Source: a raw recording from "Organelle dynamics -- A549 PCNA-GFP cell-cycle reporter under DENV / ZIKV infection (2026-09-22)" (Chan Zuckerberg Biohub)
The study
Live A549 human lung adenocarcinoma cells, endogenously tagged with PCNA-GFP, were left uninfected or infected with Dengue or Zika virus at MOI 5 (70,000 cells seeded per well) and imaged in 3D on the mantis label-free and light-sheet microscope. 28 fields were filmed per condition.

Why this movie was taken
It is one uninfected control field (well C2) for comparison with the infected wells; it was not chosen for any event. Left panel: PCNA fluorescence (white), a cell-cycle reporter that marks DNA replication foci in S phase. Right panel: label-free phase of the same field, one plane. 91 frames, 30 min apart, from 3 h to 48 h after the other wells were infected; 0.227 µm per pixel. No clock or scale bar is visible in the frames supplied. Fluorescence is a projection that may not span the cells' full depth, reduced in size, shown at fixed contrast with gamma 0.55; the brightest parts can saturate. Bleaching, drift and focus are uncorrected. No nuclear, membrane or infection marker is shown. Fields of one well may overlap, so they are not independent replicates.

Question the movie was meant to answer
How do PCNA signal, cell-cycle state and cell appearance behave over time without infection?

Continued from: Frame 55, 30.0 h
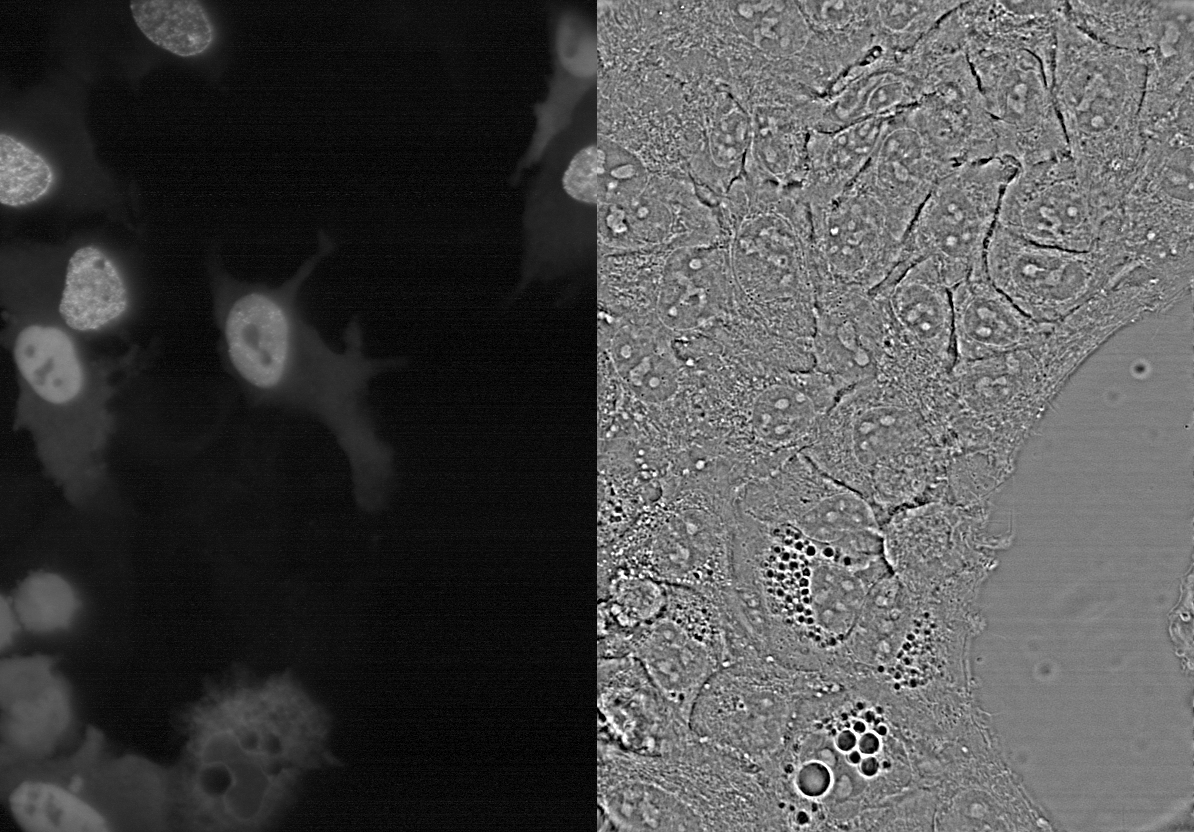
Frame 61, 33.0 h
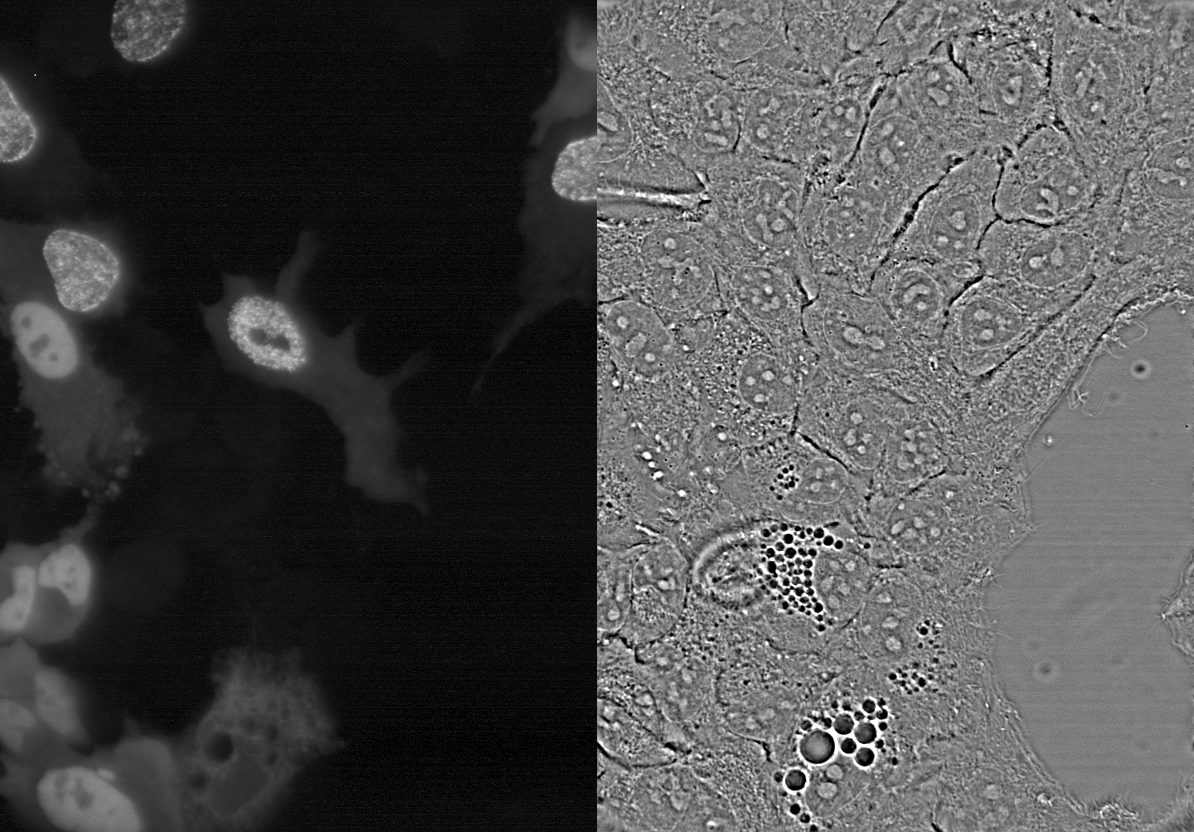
The long-smooth cell nearest the middle commits to DNA replication, with PCNA loading abruptly. The faint foci of 30 h become bright, separate ones by 30.5 h while the nucleoplasm between them darkens, as expected if free clamp moves onto DNA. By 32-33 h the foci are finer and crowd the nucleus around its excluded nucleolus, probably as more origins fire. Its total nuclear PCNA also climbs by about half within these hours, as the cell rebuilds a proliferative supply. The other nuclei seen entering S phase here likewise began with separate, bright foci that later became finer, so this start looks usual, only with stronger contrast; it gives no evidence of replication stress by itself.

The replicating nucleus to its left keeps fine foci, and the adjacent smooth nucleus, its sister, shows none. That smooth cell's trailing edge breaks into small PCNA-containing bodies at 33 h, probably blebs or retraction remnants.

The left-edge sisters both complete division: paired nuclei have regained PCNA by about 31 h and are smooth with visible nucleoli at 33 h, consistent with G1.

Vacuoles enlarge in the dim lower cell, and its dim signal persists, so it survives. Beside the upper vacuolated cell, another cell contracts at 33 h, perhaps rounding for mitosis.

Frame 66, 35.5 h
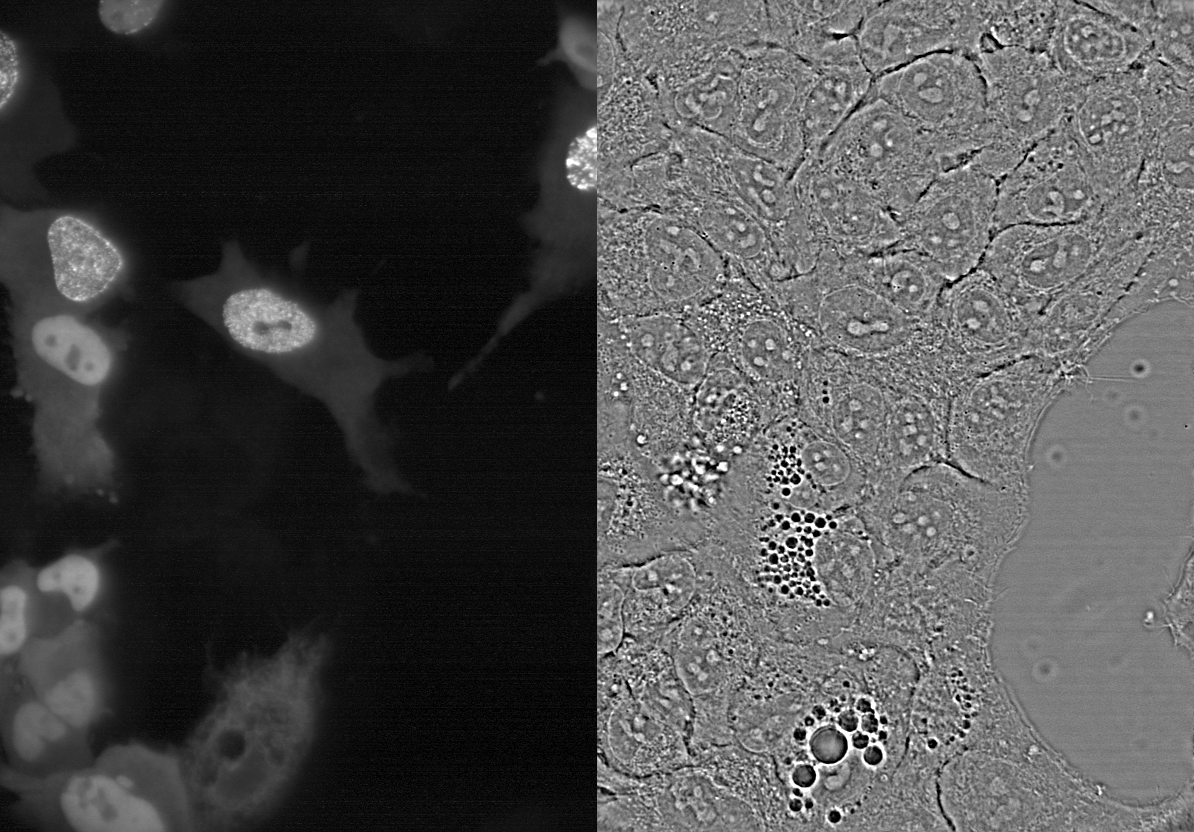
Division is outpacing loss among the cells with little PCNA, and vacuoles do not prevent it. A cell carrying small vacuoles rounds up at 34.5 h on retraction fibres, still anchored to its matrix, and by 35-35.5 h two granular bodies have replaced it and are flattening. Another rounded cell near the top at 34 h becomes a pair by 34.5 h. The cell that contracted at 33 h is replaced by two compact bodies at 33.5 h, probably daughters. A refractile, granular cluster then persists nearby, so blebbing or death of one remains possible.

Two tagged nuclei reach the end of S phase. At the right edge, bright, coarse PCNA clusters emerge from 34 h, as expected for late-replicating heterochromatin. In the uppermost nucleus, one of the two sisters that began at 22 h, foci are coarse and separate at 34.5-35 h and almost all gone by 35.5 h. The other sister, at the upper-left edge, is still focal, so they finish apart although they started together.

The middle cell and its replicating neighbour keep dense foci. The smooth cell does not enter S; its marginal PCNA-containing bodies dwindle as its tail retracts, favouring transient blebs or retraction over fragmentation. The left-edge granddaughters remain smooth, about 5-6 h after mitosis.

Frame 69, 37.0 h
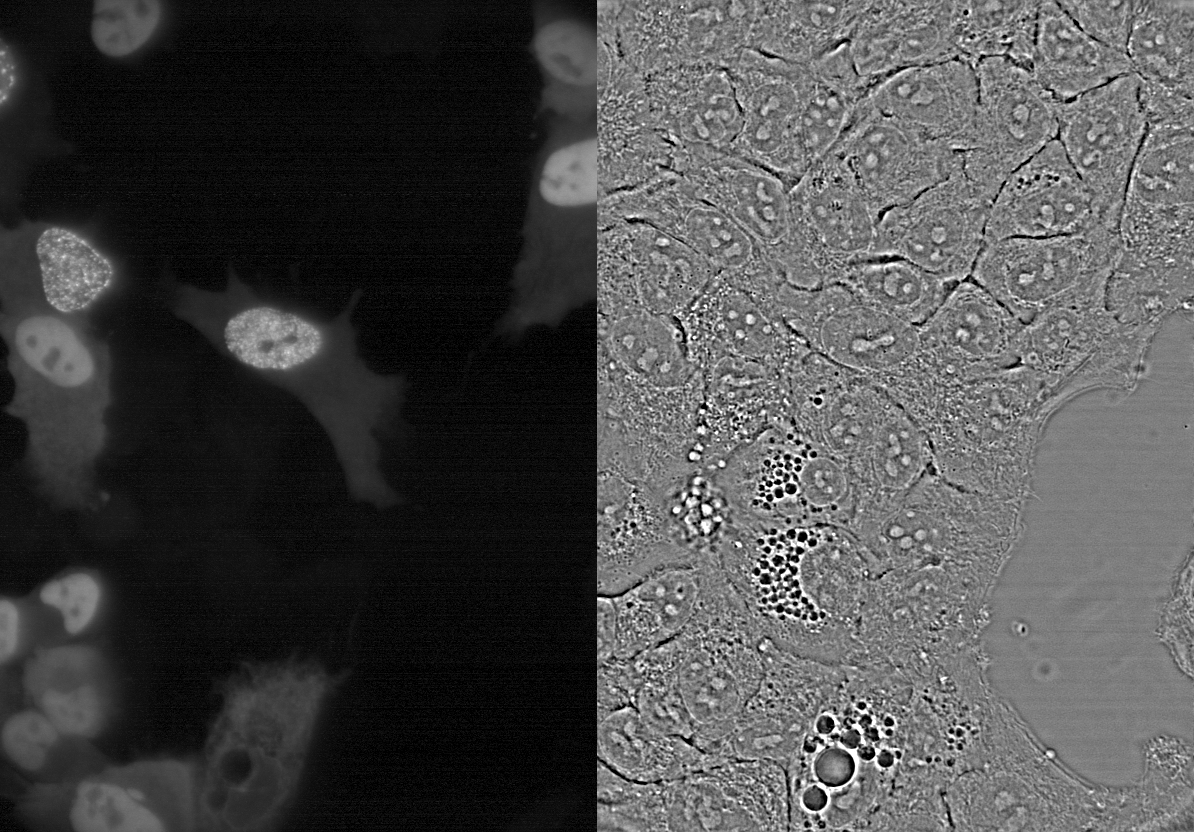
Two more cells finish copying their DNA. The right-edge nucleus loses the bright PCNA clusters seen at 35.5 h almost completely by 36 h and is smooth around its nucleoli by 36.5 h, as expected when the last, probably heterochromatic, forks release their clamps; having become focal at about 24-24.5 h, it replicated for roughly 12 h. The uppermost nucleus is also smooth by 36 h, after an S phase of about 14 h. Both are now probably in G2. The uppermost cell's sister keeps separate late-S foci at the upper-left edge.

The replicating nucleus above the smooth cell is moving later in S phase: its foci become brighter and more separate, and many line the nuclear rim. The middle cell keeps dense foci about 7 h after starting. The left-edge granddaughters stay smooth, still consistent with G1.

The smooth cell's marginal bodies increase at 36 h, then nearly vanish while its nucleus stays intact, strengthening the case for transient blebs or retraction remnants. The refractile cluster contracts into bead-like bodies without a visible nucleus. A granular daughter earlier in the movie looked similar before reattaching, so death cannot be told from rounding here.

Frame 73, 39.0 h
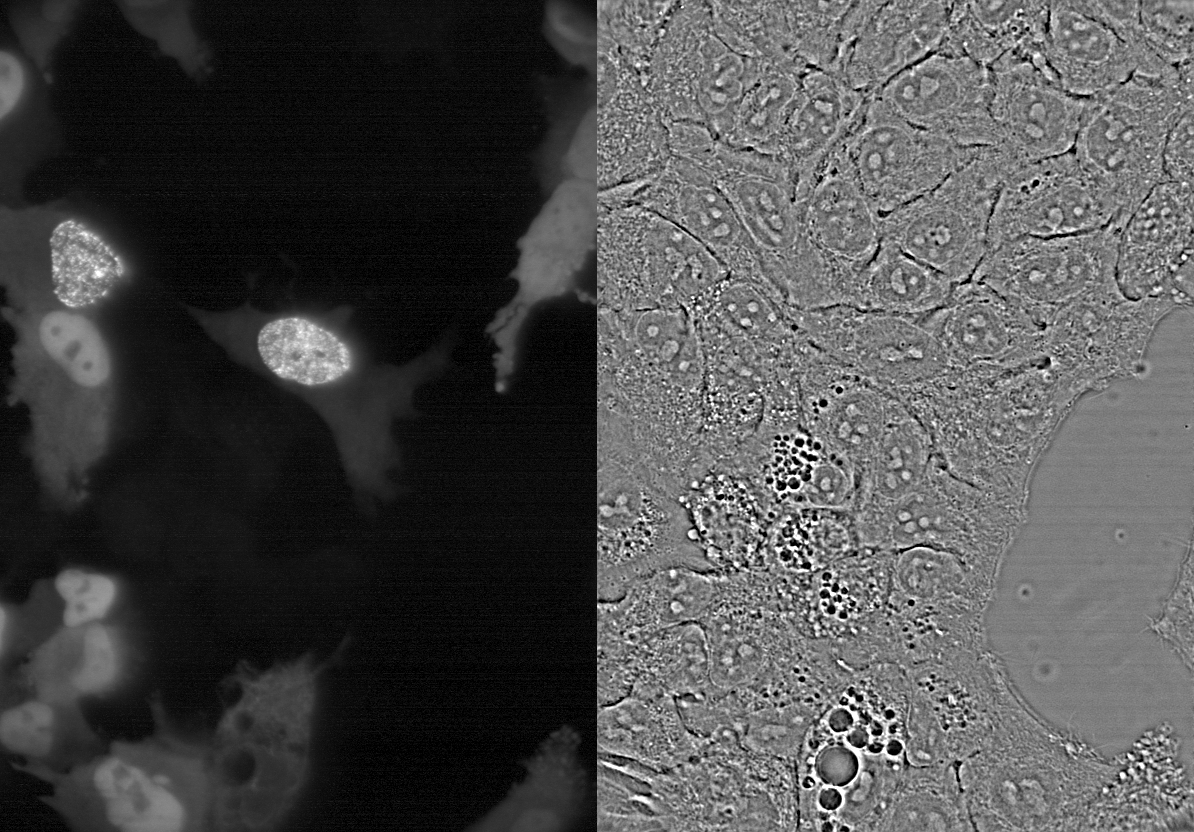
Two tagged cells that had just finished replicating now divide. The right-edge nucleus is intact at 37.5 h; by 38 h PCNA fills a rounded cell, implying envelope breakdown, and by 38.5-39 h it respreads with ragged protrusions, probably as daughters partly outside the field. Its G2 lasted about 2 h. The uppermost cell follows the same timing, with two dim cells respreading at its edge, 24 h after its own birth.

The lower of the paired vacuolated cells also rounds at 38 h and yields two bodies by 38.5 h. Vacuoles appear in both, so they persist through division and are shared between daughters.

The refractile cluster broadens into a granular, spreading cell, which argues against its death.

The focal nucleus at the upper-left edge, the uppermost cell's sister, turns smooth by 37.5 h, ending an S phase of about 15.5 h, longer than its sister's 14 h after a simultaneous start. The replicating nucleus above the smooth cell gathers brighter clusters, suggesting late S. The middle nucleus's foci brighten as its PCNA signal rises by over a third between 37.5 and 39 h. The smooth cell and visible left-edge granddaughters still show no foci.

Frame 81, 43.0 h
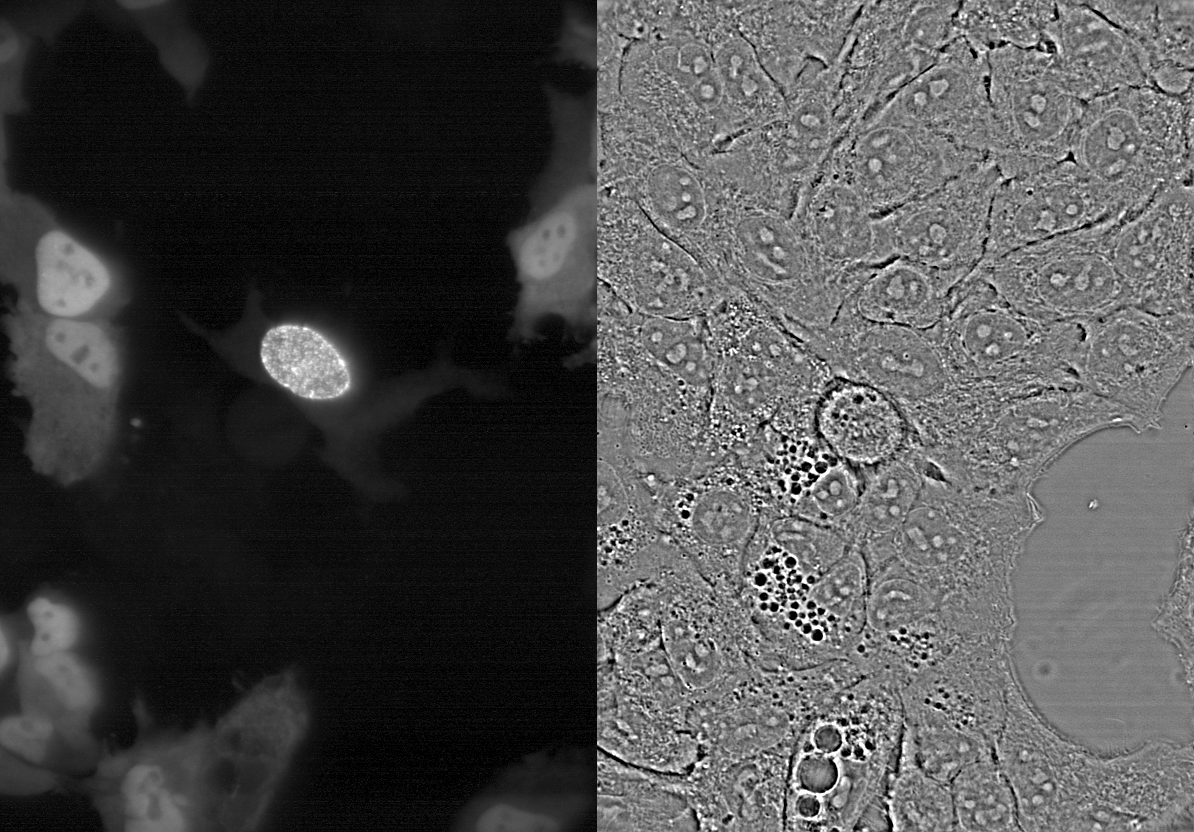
The replicating central daughter, above its smooth sister, completes S phase. Its PCNA gathers into bright clusters that grow fewer and larger by 41-41.5 h, and by 42 h the nucleus is smooth around its nucleoli, as the last forks release their clamps. Replication took about 17 h, like the left-edge sisters. At the upper-left edge, the uppermost cell's sister enters mitosis: PCNA fills its rounded body at 39.5 h and two bodies have replaced it by 40-40.5 h. Its G2 was about 2 h and its cycle about 25.5 h, 1.5 h longer than its sister's.

The middle cell is still replicating after 13 h, with dense foci now conspicuous at the nuclear rim, suggesting mid S. The smooth cell still shows no foci. The left-edge granddaughters, about 12-13 h after mitosis, have outlasted their mothers' 3.5-5.5 h G1, perhaps because of crowding. The right-edge cell has rebuilt a smooth nucleus, consistent with G1.

A vacuole-bearing cell rounds up by 43 h, probably for mitosis; its faint diffuse signal fits low PCNA or autofluorescence concentrated by rounding. The former refractile cell is now flat with a visible nucleus, confirming survival, and the island advances into the gap.

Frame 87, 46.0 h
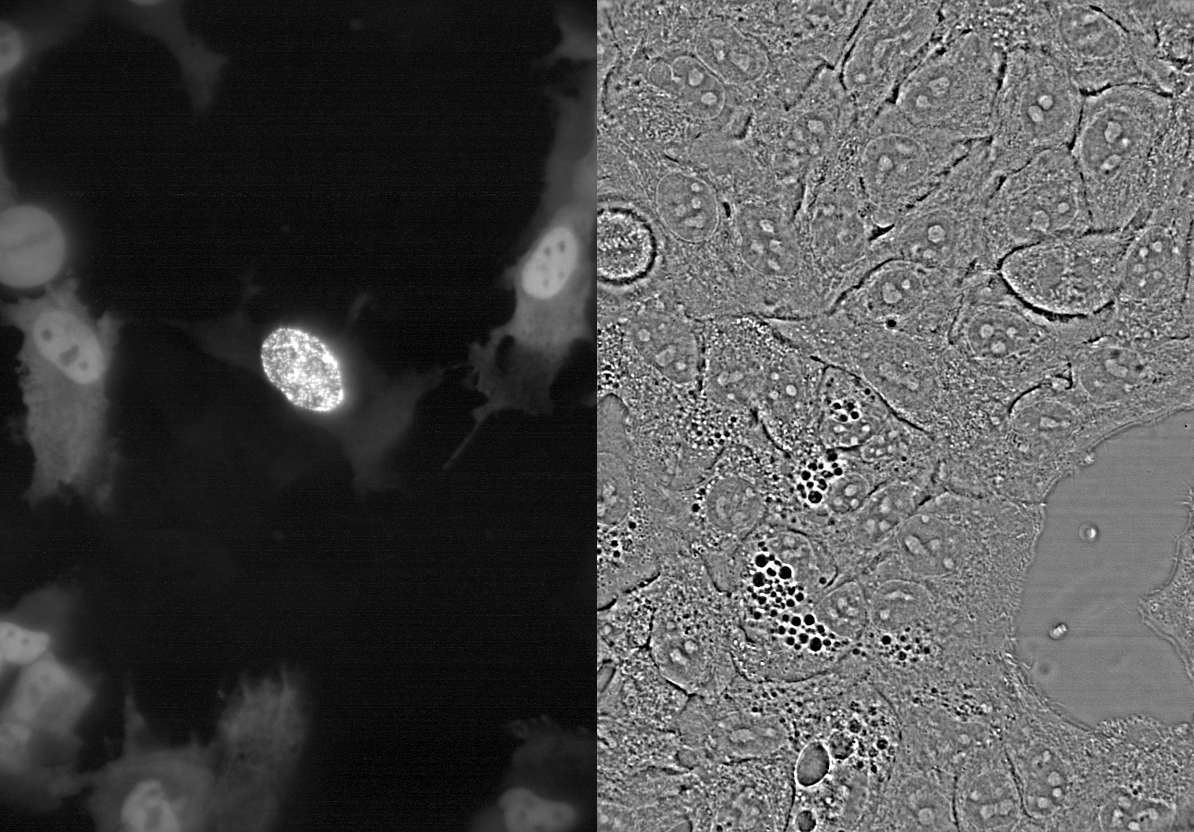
The replicated central daughter completes G2 and reaches metaphase. Its nucleus is intact at 45.5 h; by 46 h the cell is round, PCNA fills it, and a dark band marks the aligned chromosome plate, which no longer binds the clamp. G2 lasted about 3.5-4 h. Born near 18.5 h, it has taken about 27.5 h from one mitosis to the next, most of it in S phase. Its sister, just below, shows no foci over the same span.

The middle cell is still replicating after 16 h. Its foci brighten and become coarser and more separate, suggesting a shift from mid toward late S.

The rounded vacuole-bearing cell did divide: two compact bodies replace it at 43.5 h and flatten by 44-44.5 h. Its faint signal fades as they spread, fitting concentration by rounding. Another cell on the right retracts at 46 h, probably for mitosis. The right-edge cell keeps a smooth G1-like nucleus while drawing its margin into thin retraction fibres.

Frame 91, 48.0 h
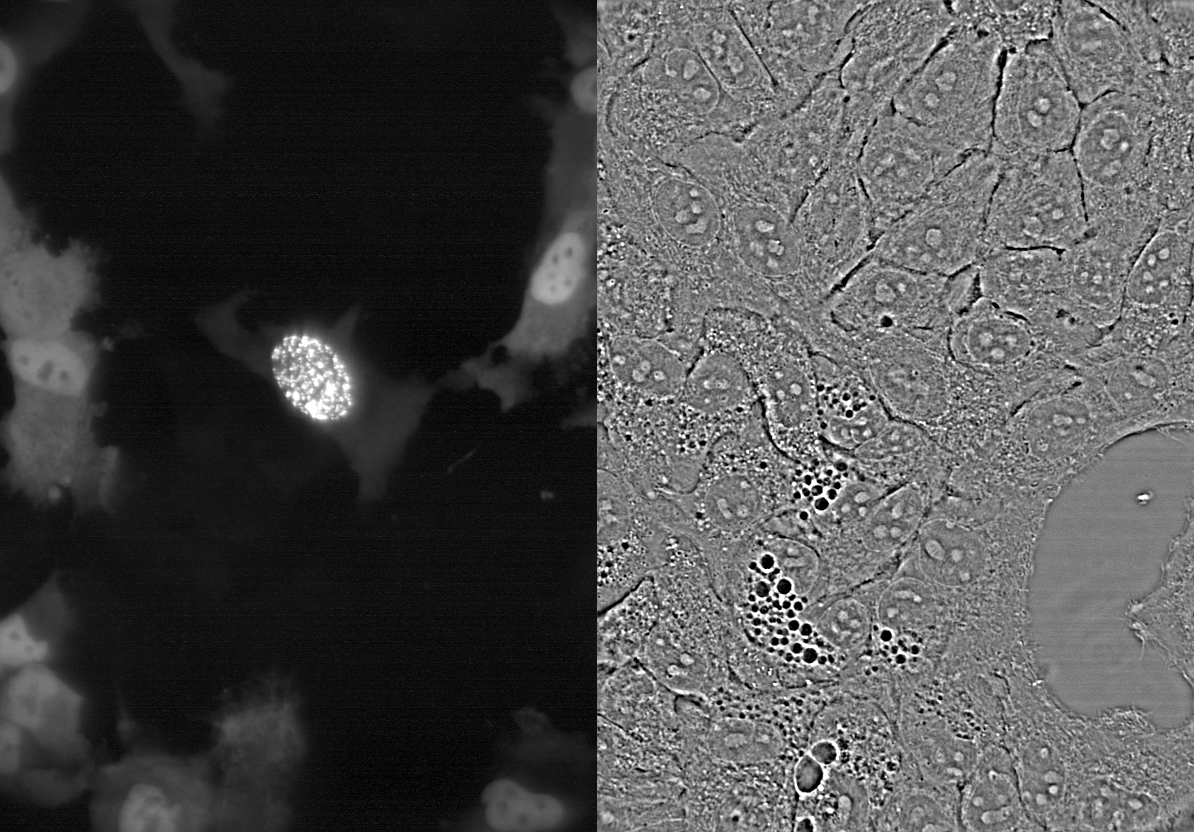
The metaphase cell exits mitosis quickly and starts rebuilding a nucleus. The plate is gone and the cell is irregular by 46.5 h; by 47 h it has flattened with a ragged margin, and by 47.5-48 h faint nucleolar gaps appear in its diffuse PCNA. A sister is probably beyond the field edge. The cell that retracted on the right also divided: two compact bodies at 46.5 h flatten by 47-47.5 h.

The middle cell moves further into late S phase. Its foci become larger and better separated as the nucleoplasm between them darkens, but they persist 18 h after onset, so this is the longest S phase timed here and remains unfinished. Replication stress could slow it, though slow late replication alone would look the same.

The smooth central daughter ends without foci 29.5 h after birth, most consistent with prolonged G1 or quiescence. The lower-edge cell, smooth since its S phase ended near 18.5 h, has also gone about 29.5 h without visible mitosis; it looks held after replication, perhaps linked to the small body beside its nucleus. The right-edge nucleus stays smooth about 9 h after division, while its retraction fibre leaves a remnant behind. Vacuolated cells survive, and the dim cell's largest vacuole has shrunk since about 40 h, so vacuoles alone cannot indicate infection.

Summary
These A549 cells proliferate as an adherent epithelial island, alternating PCNA loading onto replication forks with mitosis. The central cell replicates from 3 h or earlier to 15.5 h and divides at 18-18.5 h. The left-edge sisters begin S phase at 8.5 and 10.5 h, finish at 24.5 and 27.5 h and divide at 29-30 h, after cycles of 24-25 h. The uppermost sisters enter S together at 22 h and divide at 38 and 39.5 h. At mitosis PCNA fills each rounded cell, then returns to the daughter nuclei. One central daughter replicates from 25 to 42 h and reaches metaphase at 46 h; the other is still smooth at 48 h. The central cell's neighbour, smooth since 3 h, starts replicating at 30 h. The left-edge granddaughters followed in view show no foci. Cells with little PCNA keep dividing, one probably into three, and the island crowds and narrows its gap. I saw no confirmed death.

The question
The movie answers it partly. Without infection, tagged cells cycle but not uniformly: S phases timed from start to end took about 12-17 h, with one unfinished at 18 h, longer than the 7.2 h reported in HeLa (PMC3447815); G2 in cells that divided took about 1-4.5 h, and G1 from about 3.5 h to at least 29 h without foci. The 3 h and 39 h frames contrast focal with smooth nuclei; the 30 h frame shows PCNA filling mitotic cells; the 48 h frame shows coarse late-S foci. Label-free images show rounding, respreading, crowding and vacuoles in surviving cells. Few cells are tagged, several are cut by the edge, and smooth nuclei need history to separate G1 from G2. One field cannot define the control population or a viral effect.

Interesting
1. Central sisters diverge: one goes from birth to mitosis in 27.5 h, while the other shows no foci for 29.5 h. Because it was followed from birth, G1 or quiescence fits better than G2 arrest. In another study about 21% of A549 cells lowered CDK2 activity after mitosis in a p21-dependent way (PMC11876327), so inherited damage is a reasonable guess. Test with a CDK2 reporter and p21 and 53BP1 staining.

2. Two cells wait in different places. The long-smooth neighbour enters S phase after 27 h without foci and is still replicating 18 h later; its bright, separate first foci resemble those of other cells here, so only the long wait and long S phase set it apart. The lower-edge cell finishes S near 18.5 h and then keeps one smooth nucleus for 29.5 h beside a small PCNA-containing body, suggesting arrest after replication, perhaps linked to a micronucleus. The timings are clear, though much of this cell lies outside the field; the causes are guesses. Test with EdU, DNA content, p21 and γH2AX staining.

3. An untagged binucleate cell rounds as one at 24 h and leaves three bodies by 25 h, all of which survive to spread or reattach. A tripolar division is likely; DNA and centrosome markers would settle it.

4. Vacuoles appear without virus, exclude the dim cell's fluorescence, grow until about 40 h and then shrink; in another cell they persist through division. Two other control fields of this well also contain vacuolated cells. Swollen endosomes or macropinosomes are possible; test with dextran uptake, LAMP1 and lipid dyes, across imaging doses.

